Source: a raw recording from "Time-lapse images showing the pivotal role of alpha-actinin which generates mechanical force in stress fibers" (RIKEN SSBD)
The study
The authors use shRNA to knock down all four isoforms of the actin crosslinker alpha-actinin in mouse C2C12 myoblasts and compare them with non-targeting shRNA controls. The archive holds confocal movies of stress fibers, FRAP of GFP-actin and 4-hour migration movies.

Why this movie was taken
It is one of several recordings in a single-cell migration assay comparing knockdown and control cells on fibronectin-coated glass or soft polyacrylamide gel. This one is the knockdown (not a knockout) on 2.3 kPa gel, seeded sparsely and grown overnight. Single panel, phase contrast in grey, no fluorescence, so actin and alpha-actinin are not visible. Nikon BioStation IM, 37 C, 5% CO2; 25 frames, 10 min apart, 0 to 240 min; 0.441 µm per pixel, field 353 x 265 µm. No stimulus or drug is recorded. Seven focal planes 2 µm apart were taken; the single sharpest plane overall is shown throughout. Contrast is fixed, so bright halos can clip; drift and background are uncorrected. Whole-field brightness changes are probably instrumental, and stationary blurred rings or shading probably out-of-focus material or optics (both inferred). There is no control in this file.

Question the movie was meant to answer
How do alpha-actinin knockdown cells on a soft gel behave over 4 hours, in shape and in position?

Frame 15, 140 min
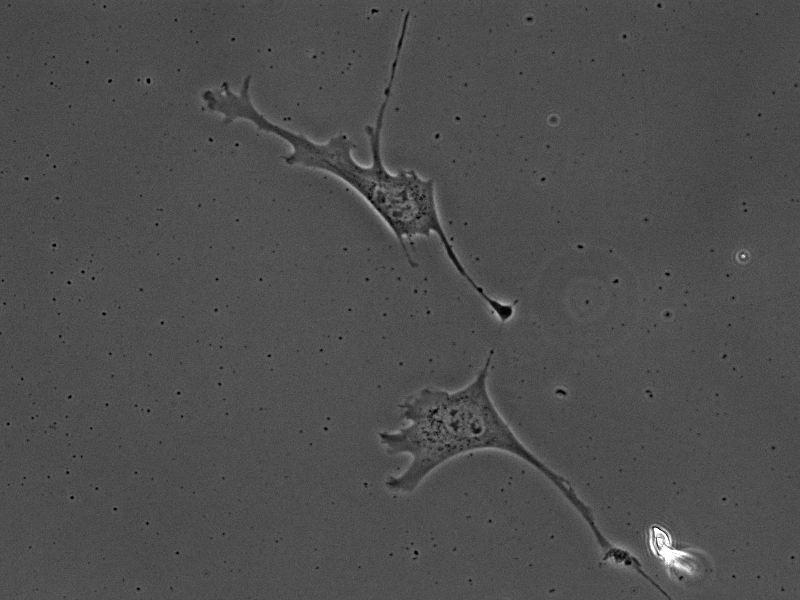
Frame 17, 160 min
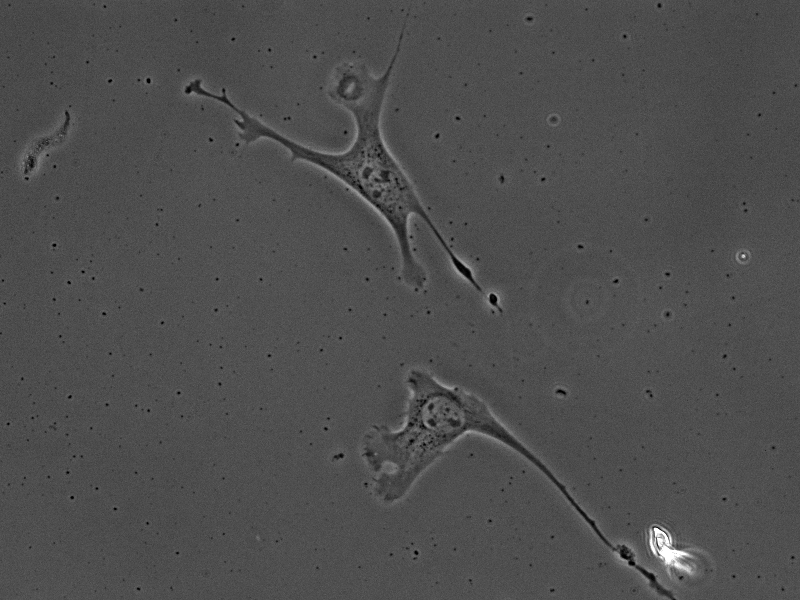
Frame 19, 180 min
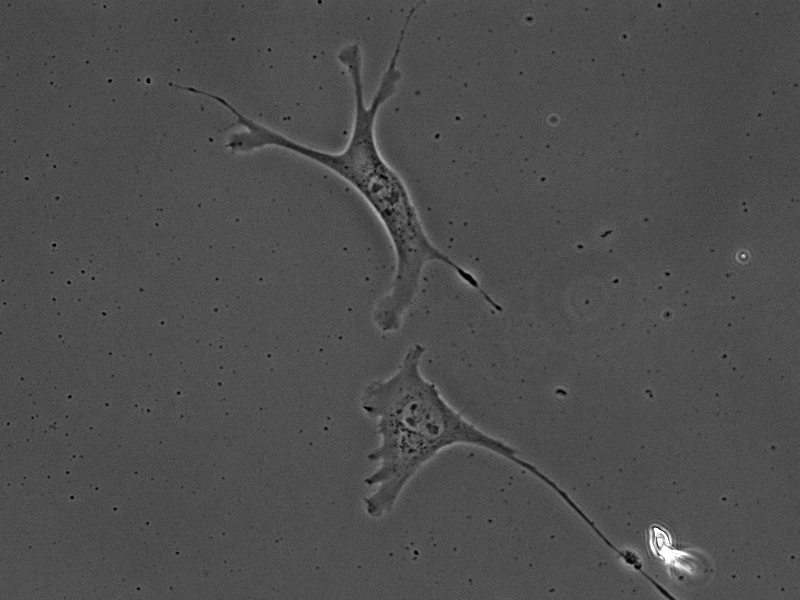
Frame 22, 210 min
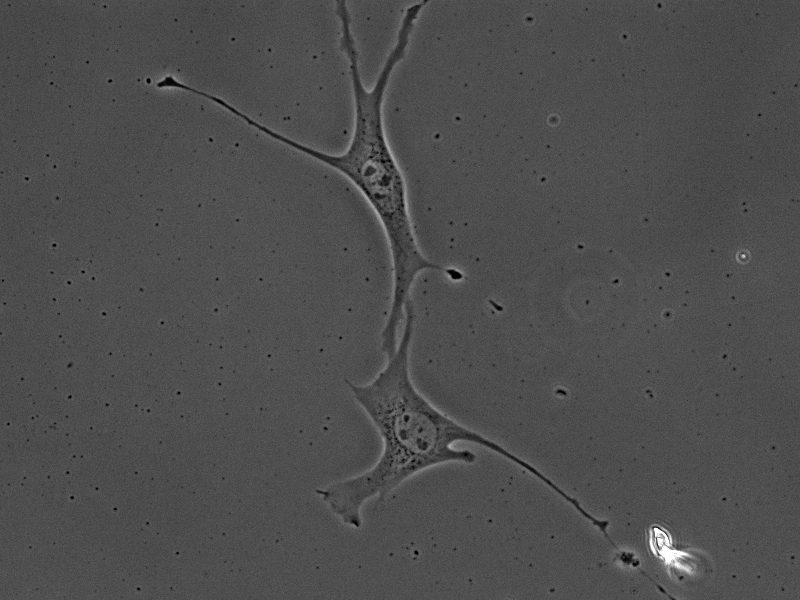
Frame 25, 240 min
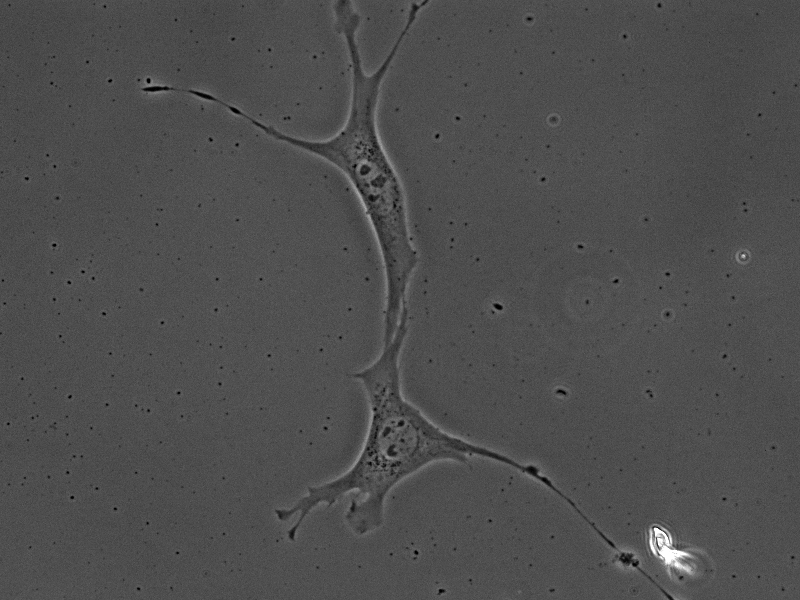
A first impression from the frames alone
The nucleus parks at the inherited branch point and stays there while the arms keep ruffling. Seen: the upper daughter's nucleus travels up the inherited forked process and slows near where the mother's fork vertex stood at 0 min. From about 160 to 240 min it stays within roughly 10 µm of that place, apart from a short slip back and recovery, although protrusion continues in several arms. The notes put the end of migration down to competing fronts and did not point out that the stop coincides with the old fork. Inference: the branch point may trap the cell, because three adherent arms pull in different directions and the nucleus settles where tension balances. If so, an ancestor's shape sets both the route and the stopping place of a post-mitotic run. One cell cannot exclude coincidence, since the post-division burst of motility may simply have run out there.

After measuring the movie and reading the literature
Daughter cell's nucleus stops near mother's old fork
After a mouse muscle precursor divided, one daughter moved into the forked arm left by its mother and its nucleus stopped where that fork had first stood, but this happened at only one of the three inherited branch points seen, so a fork that traps cells is not shown.

A nucleus settled at only 1 of 3 inherited branch points in six movies, and the tests that could be run go against a trap. Arm cutting, Y-shaped patterns and force measurement could not be run.

What is seen. The mother divides at about 60 min without withdrawing its long forked arm. The upper daughter sends a lamella up that arm and its body follows. There is no drift. The nucleus slows from 130 min, and from 150 to 240 min stays 1.8-4.9 µm from where the fork stood at 0 min, while the arms go on changing. The reader's description is right.

What weakens the reading. The fork was not a fixed landmark. As division ended it slid about 15 µm, before the daughter's body arrived. From the fork the daughter actually met, the nucleus rests 12-20 µm away; reading error cannot close that gap. A lamella then covered the fork, and from about 150 min the cell had new upper-left and lower arms. It rests as a newly multipolar cell, not simply in the mother's Y.

Other branch points did not hold a nucleus. The sister lingered about 6-10 µm from its own fork for 50 min, then moved to 37 µm. In knockdown movie 0207_11 the nearest daughter never entered the mother's branched lower arm; the node was left as a nucleus-free fragment.

Stopping does not need a fork. The lower daughter in 0207_12 followed an unbranched arm, became multipolar and slowed at a similar age after division. An undivided control nucleus stayed within 5.5 µm radius for 80 min.

What favours the reading. The match to the original fork is close, mean 3.5 µm. The nucleus is stiller than the 0207_12 lower daughter (radius 5.0 against 13.9 µm over 80 min). That cell's sister was still moving 8-11 µm per 10 min at comparable ages, so age alone does not explain the stop. Slowing also precedes sister contact.

Processing. One focal plane is shown throughout, without projection or averaging, so display did not create the stop. The recording ends at 240 min; a later departure would be missed.

Literature. Daughters re-occupying the mother's footprint along retraction fibres is established (PMC7614879), as is stalling of branched cells at junctions (PMC12757058). Left as new is one nucleus stopping at the mother's original fork position. The source paper could not be found.

Conclusion. The coincidence of place is real in one cell. Footprint re-occupation followed by loss of polarity is the best account (about 75%, inferred); a fork effect is about 8-10%. All branch points counted are in knockdown cells, so nothing is claimed for controls or for alpha-actinin.

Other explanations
1. Inherited branch point traps the nucleus by tension balance (about 10%). For: within 5 µm of the 0-min fork for 90 min; inherited left and top arms persist. Against: the fork had moved about 15 µm before arrival; the sister stayed about 6-10 µm from its own fork for 50 min, then left; the 0207_11 daughter never entered its node; an undivided KD cell in 0204_7 passed the place of a three-arm junction (4.7 µm) and left it 70 µm behind. The sister's 50-min linger is weak support for a transient hold, but it began next to its fork. No force data.
2. The post-division run simply ended with time (about 10%; overlaps the best account). For: 0207_12 lower daughter slows at a similar age without a fork. Against: its sister still moved 8-11 µm per 10 min at 125-155 min after anaphase, and the 0204_12 upper daughter made steps of 2.2-7.1 µm at 115-165 min, so age alone does not fix a stop.
3. Sister contact alone (about 4%): it comes 40-50 min after the nucleus reaches the place; may help hold it later.
4. Drift, plane choice, splicing or projection (<1%): no drift; one fixed focal plane throughout, no projection or averaging. The 240-min end of the recording does limit the claim: a later departure would be missed.

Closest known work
Nearest: PMC7614879 (opened at passages), Ganguli 2023: daughters respread along retraction fibres to re-occupy the mother's footprint, a physical memory of shape. Same: inherited adhesions guide the daughter. Differs: MCF10A cells, respreading and shape overlap, no long forked arm or stopping place in the passages read. Left as new: one daughter's nucleus stopping at the mother's original fork position, n = 1.
PMC12757058 (opened at passages): branched macrophages and HUVECs on hexagonal networks; competing protrusions set residence at junctions, and some HUVECs are stuck there. Same: stalling at branches. Differs: imposed pattern, no inheritance through division.
PMC7619237 (opened at passages): isomorphic division keeps interphase shape through mitosis and affects daughter size and fate. Same: arms kept through mitosis. Differs: endothelial and neural crest cells; no stopping at forks in the passages read.
PMC11347286 (opened at passages): alpha-actinin depletion in myoblasts; no division.
PMC4872764 (abstract in a check, not opened): elongated mitosis in 3D collagen.

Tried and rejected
Template tracking slipped on several nuclei (main sister, 0204_7, both 0207_12 daughters, upper 0204_12 daughter, 0204_12 mother, late 0207_9); those tracks were re-read by hand or not used. My first draft said the 0207_12 and 0204_12 daughters were all still moving at comparable ages; re-reading shows the lower 0207_12 daughter slowed, so this was corrected. Drift and splicing rejected. No significance test of stop-to-fork distance: only 3 inherited branch points. Tight parking is not universal: 80-min radii were 17-34 µm (0204_12 neighbour), 11-24 µm (0204_12 lower daughter), 12-15 µm (main sister), 39-46 µm (0204_7), so the measure separates moving from parked nuclei.

